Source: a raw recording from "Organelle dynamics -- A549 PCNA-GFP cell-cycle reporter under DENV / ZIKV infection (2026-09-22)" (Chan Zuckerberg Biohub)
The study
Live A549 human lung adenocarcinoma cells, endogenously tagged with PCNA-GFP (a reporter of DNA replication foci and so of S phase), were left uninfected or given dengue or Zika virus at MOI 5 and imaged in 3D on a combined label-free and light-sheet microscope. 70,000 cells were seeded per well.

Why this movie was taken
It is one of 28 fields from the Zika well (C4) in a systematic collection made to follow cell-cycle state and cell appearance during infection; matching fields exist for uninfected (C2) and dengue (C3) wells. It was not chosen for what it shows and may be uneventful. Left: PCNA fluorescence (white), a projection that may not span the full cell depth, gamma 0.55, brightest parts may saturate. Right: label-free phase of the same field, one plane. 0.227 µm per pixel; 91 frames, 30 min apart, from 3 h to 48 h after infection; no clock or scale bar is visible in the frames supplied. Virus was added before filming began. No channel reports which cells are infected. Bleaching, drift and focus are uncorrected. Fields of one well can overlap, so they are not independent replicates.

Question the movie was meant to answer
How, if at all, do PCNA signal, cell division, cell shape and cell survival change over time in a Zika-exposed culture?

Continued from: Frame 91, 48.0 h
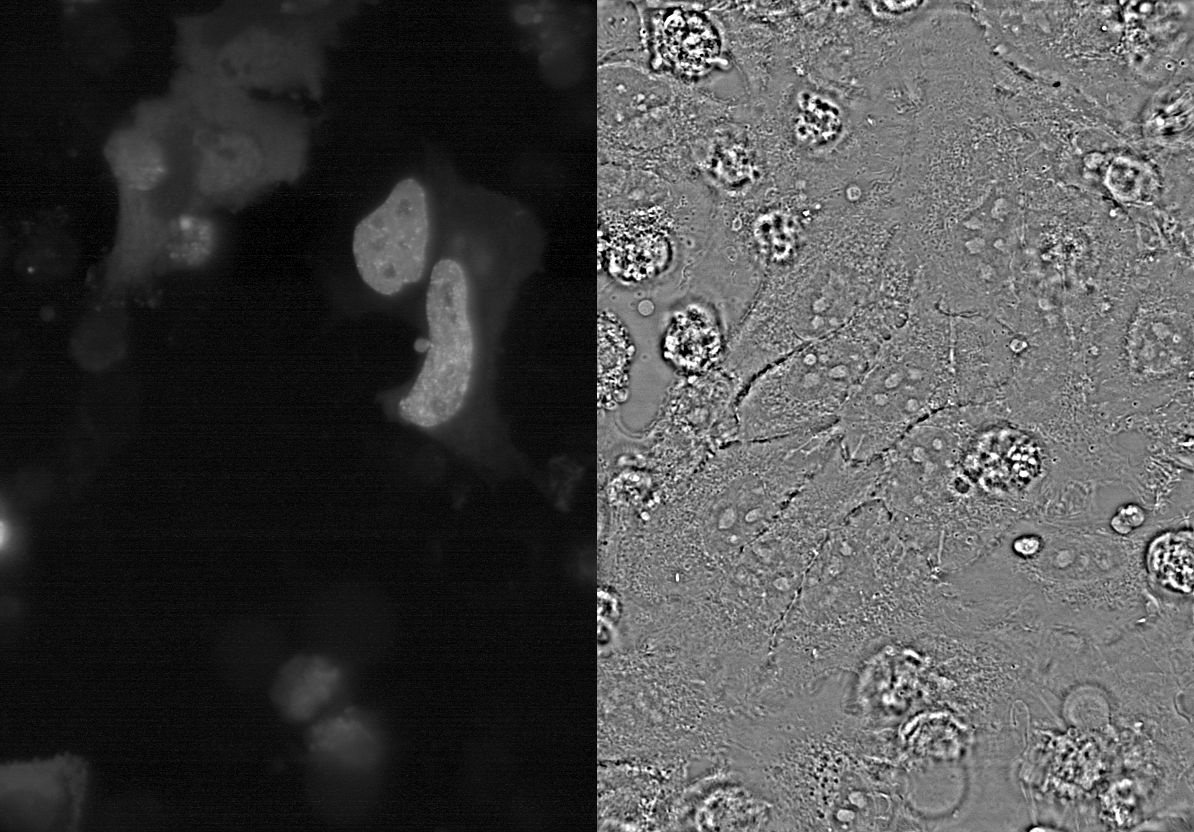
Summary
A549 cells replicate their DNA once per cycle. PCNA clamps load at replication sites in S phase, shift to coarse foci late in S, unload in G2 and spread through the cell when the nuclear envelope breaks down. Here the culture cycled asynchronously from 3 h: four of seven clear PCNA-positive nuclei were in S, and PCNA-positive divisions followed from about 6.5 h to 16.5 h. Three long-smooth G1 nuclei later began replicating, at about 13, 19 and 23 h, and the daughters born at 6.5 h entered S at 18.5 to 19.5 h. The first long-smooth cell completed S in about 12 h and divided at 27.5 h, and its daughters re-entered S at 33.5 to 34 h. Others took 15 to 16 h over S. Further PCNA-positive cells went through mitosis at about 25, 37.5 and 39 to 41.5 h.

Probable apoptosis began at 18 h among recent daughters and spread, clustering at 23.5 to 24 h, 29 h and 31.5 to 33 h. Dying cells retracted, blebbed, rounded and often ballooned. At 48 h two sister nuclei were still replicating amid dead cells, while many flat PCNA-dim cells survived.

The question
The movie answers this in large part once compared with other fields. Replication and division continued: G1 cells entered S (14 h and 26 h frames), S-phase nuclei remained at 38 and 48 h, and S and G2 lasted about as long as in uninfected cells, so there was no culture-wide block. Survival fell: one rounded cell at 3 h, probably mitotic, contrasts with several dying cells at 26 h and many by 38 to 48 h. Two more Zika fields show the same late rise, with rounded, refractile cells covering about 10 to 13% of the field after 42 h. Three uninfected fields filmed alike stayed at about 2 to 6%, much of it dividing cells, lipid droplets and crowded borders, and kept filling with cells. Imaging light and crowding alone are therefore unlikely causes, and apoptosis of A549 cells about 48 h after high-dose Zika infection has been reported (cited in PMC7349056). Each condition is still one well, and no stain shows which cells were infected. Cell shape changed mainly through division and death. Bright PCNA nuclei became fewer, but death, dilution, movement and bleaching all contribute, so this does not measure a falling S-phase fraction.

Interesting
1. PCNA re-import varied after mitosis. The central daughters had PCNA-marked nuclei within an hour, as uninfected daughters did within about 0.5 to 1.5 h, whereas those from 41.5 h, after a mitosis of about 2 h, were still dim at 48 h. Yet the 6.5 h daughters were also slow, too early for much viral effect. Confidence in the difference is moderate, and in a viral cause low. An NLS reporter with an infection stain would test it.

2. One large-nucleus cell collapsed at about 29 h, only 6 h into S, after its foci had faded to less than half their first contrast. Uninfected foci also soften in mid-S, but less, so replication may have slowed before apoptosis. I am confident that it died without visible late-S foci, less so of slowing. EdU pulses, γH2AX and a live caspase reporter would test it.

3. The central sisters entered S within 30 min of each other, about 6 h after birth. An uninfected pair did so together after about 7 h, while other sisters were an hour or more apart, so tight timing is neither universal nor a Zika effect. By 48 h one of the sister nuclei was long and bent and had lost about a quarter of its PCNA signal as its cytoplasm brightened. Envelope leakage is possible, but a change in cell thickness is too; confidence is low. A lamin or cGAS reporter, with NS3 or dsRNA staining, would test it.

